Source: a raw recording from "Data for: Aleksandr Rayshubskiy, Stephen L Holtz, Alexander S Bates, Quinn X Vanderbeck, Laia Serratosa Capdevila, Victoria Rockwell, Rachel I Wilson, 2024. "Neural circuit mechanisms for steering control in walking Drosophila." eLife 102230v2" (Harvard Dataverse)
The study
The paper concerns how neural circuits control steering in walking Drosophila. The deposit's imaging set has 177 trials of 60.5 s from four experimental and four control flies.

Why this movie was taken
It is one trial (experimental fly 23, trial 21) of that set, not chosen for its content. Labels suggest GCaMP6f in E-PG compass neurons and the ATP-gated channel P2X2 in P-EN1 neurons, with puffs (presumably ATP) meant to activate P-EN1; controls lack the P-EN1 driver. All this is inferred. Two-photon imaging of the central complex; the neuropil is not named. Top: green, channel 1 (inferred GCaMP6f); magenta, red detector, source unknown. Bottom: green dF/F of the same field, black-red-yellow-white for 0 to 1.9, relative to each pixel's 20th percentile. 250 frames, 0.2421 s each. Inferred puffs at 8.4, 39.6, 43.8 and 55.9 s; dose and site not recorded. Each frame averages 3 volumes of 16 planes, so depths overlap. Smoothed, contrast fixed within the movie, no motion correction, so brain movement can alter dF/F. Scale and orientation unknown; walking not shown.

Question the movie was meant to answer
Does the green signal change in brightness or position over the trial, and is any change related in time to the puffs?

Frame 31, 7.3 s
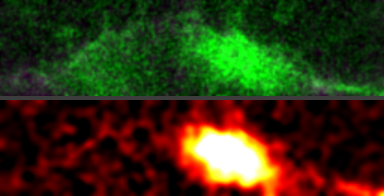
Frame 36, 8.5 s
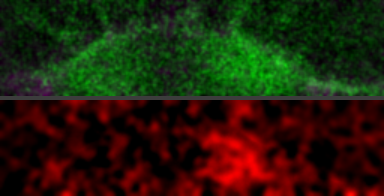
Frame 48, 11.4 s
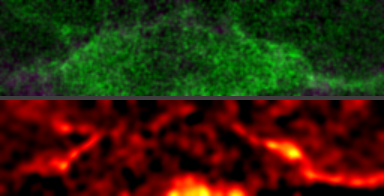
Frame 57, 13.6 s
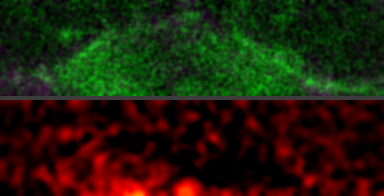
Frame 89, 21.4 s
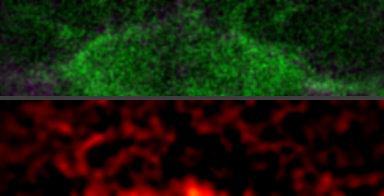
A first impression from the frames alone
Every puff arrives during, or at the end of, a burst in the same lobe. By the note times, bursts fill only about a quarter of the trial, yet all four puffs meet one. Independent timing would do this rarely (roughly 0.25 to the fourth power, ignoring that puffs may cut bursts short). The long gap between the first two puffs matches the lobe's long silence. This suggests puffs were triggered by bump position, by heading or by walking, which the background does not state. If so, some collapses after puffs are expected without any P-EN1 effect, because bursts here are short.

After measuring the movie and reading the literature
Puffs were hand-timed to the compass signal
In this one-minute recording all four puffs arrived while one part of the fly's compass was active, which fits the paper's own statement that the experimenter timed each puff by hand to make the compass signal jump as far as possible.

Limits first. Walking, the operator's display and the other trials could not be examined, so what cued the puffs is untested. One of four experimental movies goes against the coupling.

In the fly's head-direction compass, E-PG activity forms a bump whose place marks heading. In this trial the bump appears as short bursts in one lobe. The first reader noticed that every puff meets a burst and inferred state-dependent triggering.

The pixels agree: 4 of 4 puffs. The lobe is active in about a quarter of frames, yet reads 0.96, 0.79, 1.21 and 0.86 in the puff frames against a median of 0.14. Shifting the puff train gives 0.8-4%, weaker than the reader's 0.4%. In-plane motion cannot produce it: displacing the mean image 4 px changes the lobe by 1%. Averaging three volumes blurs timing by about a quarter second and merges depths, but would not create multi-frame bursts.

The reason is in print. The source paper's Methods say the bump tended to jump to the same place in a given experiment, so injections were 'manually timed ... to maximize the size of the resulting bump jump'. I infer that the operator waited for the bump to leave the landing place. The 31 s gap fits: the bottom edge stays lit until about 28 s and the lobe revives at 36.8 s.

Across four experimental movies from three flies, 12 of 17 puffs came with the pre-puff lobe above its 75th percentile (pooled p=0.0008; 8 of 13, p=0.013 without this movie). One control fly gave 3 of 9 (p=0.52). Against: fly 17 trial 32 gave 0 of 3, at regular 22 s intervals; fly 17 trial 08 is mostly near-regular and is p=0.012 by rank but 0.052 by mean level. This trial also departs from the stated 15-25 s spacing.

The reader's caution that collapse may need no P-EN1 effect partly stands: the lobe was already falling before 2 of 4 puffs. But bottom-edge signal followed 4 of 4 puffs and 0 of 2-3 other lobe ends, as the paper's bump jump predicts. That rise is clear of 200 shifted puff trains in the three other experimental movies but only p=0.085 here, and the edge flickered back up at 16-21 s without a puff. The mechanism is the paper's claim and is not tested by this movie.

So the observation is real, the trigger idea is broadly right, and it is a stated design choice. Nothing biological is new. It is a caution that pre-puff states were selected by hand, and again by the paper's inclusion rules.

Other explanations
1. Chance overlap in this trial: 0.8-4% by circular shift, before the prior that timing was manual. ~5%.
2. Automatic closed-loop trigger: predicts a fixed threshold or lag. Lags vary with threshold, one burst was not puffed, and the Methods say manual. ~2%.
3. Operator cued by walking or stable heading, with bursts reflecting walking (E-PG amplitude varying with walking is recalled knowledge). Not testable here; compatible with manual timing. ~20%.
4. Puff causes the burst, or a clock offset: burst starts at least 0.7 s before the pulse at every threshold and ends just after it, and bottom-edge signal follows by 0.3-0.6 s. ~2%.
5. Brain motion, focus or averaging: in-plane motion is too small by simulation. Overlapping depths cannot be separated, so a bump moving between depths is possible, but would still be neural movement. ~2%.
6. Natural burst ending explains the collapse: partly, for puffs 1 and 4. It does not explain the bottom-edge signal, which followed none of the 2-3 other ends.

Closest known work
PMC12279373 (opened, nearest): the source; same preparation, states the manual timing and the jump. Left over here: only the measured coincidence (4 of 4 puffs here, 12 of 17 in four movies), which is a consequence of the stated rule, not a new finding.
PMC10881397 (opened, passages): ATP onto P2X2-expressing PFL2 cells in the protocerebral bridge; same tool, different cells; no bump-dependent timing in the passages read.
PMC10881393 (opened for term search; no match for P2X2, PEN1 or trigger terms).
PMC5440168 (not opened, abstract seen): a cell population carrying heading and angular velocity connects to compass neurons to shift the bump.
Green et al. 2019, cited by the source for bump jumps: not found in search, not opened.

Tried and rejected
Duplicate frames, saturation and in-plane motion as causes: rejected.
The reader's 0.25^4 (0.004): matches independent times but overstates the evidence; circular shift gives 0.008-0.04.
My earlier claim that all 17 experimental puffs and no control puff exceed every puff-free moment is withdrawn as main evidence: in the control it used only 18 puff-free frames and a noise landing map, so it could hardly show anything. Replacement, landing maps from other puffs against 200 circular shifts: p=0.085 in the main movie, none of 200 shifts as large in each of the three other experimental movies, p=0.41 in control. A 0.3 dF/F jump added to the control raised its score from -0.003 to 0.18, still below the largest null value (0.287), so a small control jump could be missed.
My earlier tight lag of 1.9-2.8 s is withdrawn: it depends on threshold. My earlier statement on shifts after puff 3 was misindexed; per a check the shift changes by about 0.5 px in the three frames after each puff, with larger shifts (1.6-2.9 px) only later, and up to 2.6 px before puff 4.
First ROI script failed on a size mismatch and was rerun.

